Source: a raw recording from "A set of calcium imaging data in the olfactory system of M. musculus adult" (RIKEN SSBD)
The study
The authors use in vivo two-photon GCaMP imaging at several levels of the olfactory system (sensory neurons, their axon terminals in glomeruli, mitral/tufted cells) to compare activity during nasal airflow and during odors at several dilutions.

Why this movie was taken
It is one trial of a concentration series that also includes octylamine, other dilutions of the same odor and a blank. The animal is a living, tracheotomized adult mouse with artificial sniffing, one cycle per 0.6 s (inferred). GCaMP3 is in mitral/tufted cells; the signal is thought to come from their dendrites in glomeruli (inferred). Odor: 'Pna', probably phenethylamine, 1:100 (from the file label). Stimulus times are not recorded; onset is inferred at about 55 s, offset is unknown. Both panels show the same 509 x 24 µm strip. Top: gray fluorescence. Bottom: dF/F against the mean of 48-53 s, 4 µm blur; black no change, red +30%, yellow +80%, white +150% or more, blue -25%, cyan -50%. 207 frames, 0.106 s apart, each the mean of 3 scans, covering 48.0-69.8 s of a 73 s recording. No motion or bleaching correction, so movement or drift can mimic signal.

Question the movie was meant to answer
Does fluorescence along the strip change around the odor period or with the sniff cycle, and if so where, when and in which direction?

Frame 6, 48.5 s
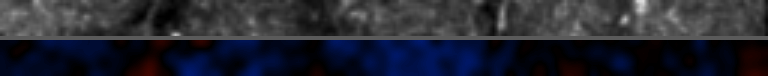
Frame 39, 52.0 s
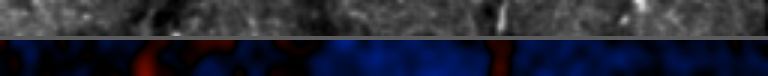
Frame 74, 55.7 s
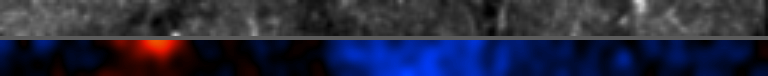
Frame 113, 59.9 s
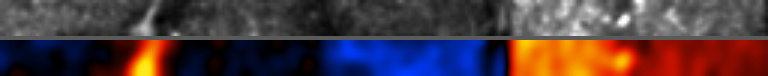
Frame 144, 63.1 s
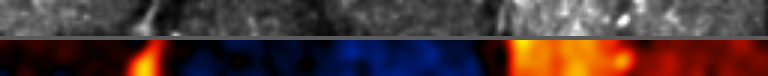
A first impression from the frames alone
The strongest responder is the last to turn on, and a slight dip comes first. Seen: this stretch and its bright body go below baseline at 55.4-55.7 s and return to about baseline by 57.3 s. The stretch switches on as a block at about 57.8 s and climbs in sniff-sized steps. Weaker neuropil between the gaps responded almost 2 s earlier. The notes report later onsets at weaker dilutions (about 59 and 61 s). Inference: odor builds up slowly to a threshold, for example because a sticky amine adsorbs to tubing or mucus, or early inhibition holds the tuft down until receptor input overcomes it. Early responses elsewhere make a simple delivery delay insufficient, unless glomeruli differ in sensitivity or the early responders reacted to the air switch.

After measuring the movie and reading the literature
Late-starting glomerulus waits longer for weaker odor
In the smell center of one living mouse, a patch dims slightly when the odor trial begins and lights up only 2.5 seconds later; in single trials of three-fold and nine-fold weaker odor it waited about 3.2 and 5.1-5.9 seconds, although another amine lit it up at once, and the cause of the wait is untested.

The decisive tests cannot be run: odor at the nostril, sensory axons and repeated dilutions were not recorded. The cause of the delay is therefore untested. All five movies come from one strip of one mouse, with one trial per condition.

The stretch beyond the border process and its bright body otherwise behave much as described. When the trial event begins, marked by the collapse of the neighbouring stretch at 55.2 s, the stretch falls about 17% below baseline for a sniff, recovers over four sniffs, switches on as a block at 57.75 s and climbs for several sniffs to more than double its baseline. The first moment of the dip is partly shared along the strip, and its later part lies near the ordinary sniff trough. The title needs narrowing: the thin stalk rises more, and the far-right stretch starts earlier only by low thresholds; by +30% or half-maximum it is later. Movement (at most 0.3 px), saturation, scan averaging and blur are too small to produce this.

The same dip and late onset occur in 3 of 3 trials of this odor. Timed from the neighbour's collapse, the wait is 2.4-2.7 s at 1:100, 3.1-3.9 s at 1:300 and 5.1-5.9 s at 1:900, in that order at every threshold. They are absent in 2 of 2 other trials: the blank gives a modest rise, and octylamine 1:900 an immediate strong one. So the glomerulus is not intrinsically slow. The proposed refutation, a constant latency, was not met, but file order runs with dilution.

My reading (inference, about 60%) is that effective input from this odor builds over seconds to a threshold. The response also ends later at higher dose and, at 1:900, peaks after the apparent end of the stimulus. Against it, another stretch responds within 0.53 s at 1:100 only, so dose-dependent odor or impurity was present early; the far-right stretch's first rise is not ordered by dilution; and sniff phase does not advance. An inhibitory hold is weaker (about 20%): at 1:900 the dip ends about 2 s before turn-on, and its size does not follow dose.

The nearest paper opened, PMC8059884, reports slow facilitating, concentration-dependent glomerular drive. What is left is the seconds-long, dose-ordered wait after a dip, which I did not find in ten searches; the probable source paper could not be read. A sticky amine in the tubing would make it ordinary.

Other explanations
1. Inhibition holds D down until input overcomes it (about 20%, lowered). For: dip in 3 of 3 Pna trials, a rise in the blank; C suppressed at once. Against: at 1:900 (1 of 3) D is back to baseline about 2 s before turn-on, so a visible hold does not last until turn-on; dip size does not scale with dose; the dip lies near the normal sniff trough, so loss of resting sniff drive may explain most of it.
2. Simple delivery delay (about 7%). Against: B reacts early and dose-dependently; C, E and stalk also react early. C alone could be the air switch, since it falls in the blank too (-0.15).
3. Session order or adaptation (about 8%). File order 7, 8, 9 coincides with falling concentration. Cannot be excluded.
4. Octylamine residue or a metabolite (about 3%). Both D and E respond to octylamine and E's first rise hardly depends on Pna dilution; D's dose order argues against residue for D.
5. Movement, focus, bleaching, averaging or display (under 2%). Shifts are at most 0.3 px, neighbours change in opposite directions at sharp borders, blank lacks it. The three-scan mean blurs timing by about 0.1 s and the 4 um blur by a few micrometres, far too little for waits that differ by 0.6-3 s. The excerpt begins at 48 s and the 48-53 s baseline precedes the event; a different baseline would change dip size but not the order of onsets. The narrow strip hides the rest of the glomerulus.

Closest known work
Nearest: PMC8059884 (opened, passages): glutamate imaging on mitral/tufted dendrites shows slow facilitating responses, and higher concentration recruits slowly increasing responses in weakly responsive glomeruli. Same: build-up over sniffs that depends on odor and concentration, matched in input and output. Left as new: a wait of seconds after a dip, lengthening with dilution in one glomerulus (3 trials).
PMC11908152 (opened, passages): glomeruli suppressed at low and excited at higher concentration. Differs: sign change across concentrations, not within a trial.
PMC12236928 (opened, passages): earlier glomeruli suppress cells of later ones; slope of concentration rise may alter rank. Differs: tens to hundreds of ms.
PMC13684750 (opened, passages): nasal metabolism delays responses about 50-200 ms; far shorter.
PMC6768483 (opened, passages): strongest dorsal region can be slowest to rise. Differs: rise time across regions.
PMC6056506 (opened, passages): TAAR glomeruli are very sensitive to phenylethylamine; no latency result in those passages.
PMC3578271 (opened, passages): true offset responses exist; D at 1:900 starts before C is released.
PMC6397951 (opened, passages): glomerulus-specific onset latencies; passages seen were methods only.
PMC6674558 (Spors 2006) not available.

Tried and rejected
Single-exponential filling with fixed threshold and no dead time does not fit (reasoning on a check latencies). Pure valve delay: rejected by B. 'The dip lasts until turn-on in every Pna trial', in my first draft, is wrong at 1:900. 'Last to turn on' fails against E at +30% or half-maximum. Sniff phase as a meter of rising drive: no advance in Pna trials; octylamine phase not used because of possible saturation. Motion and saturation rejected.

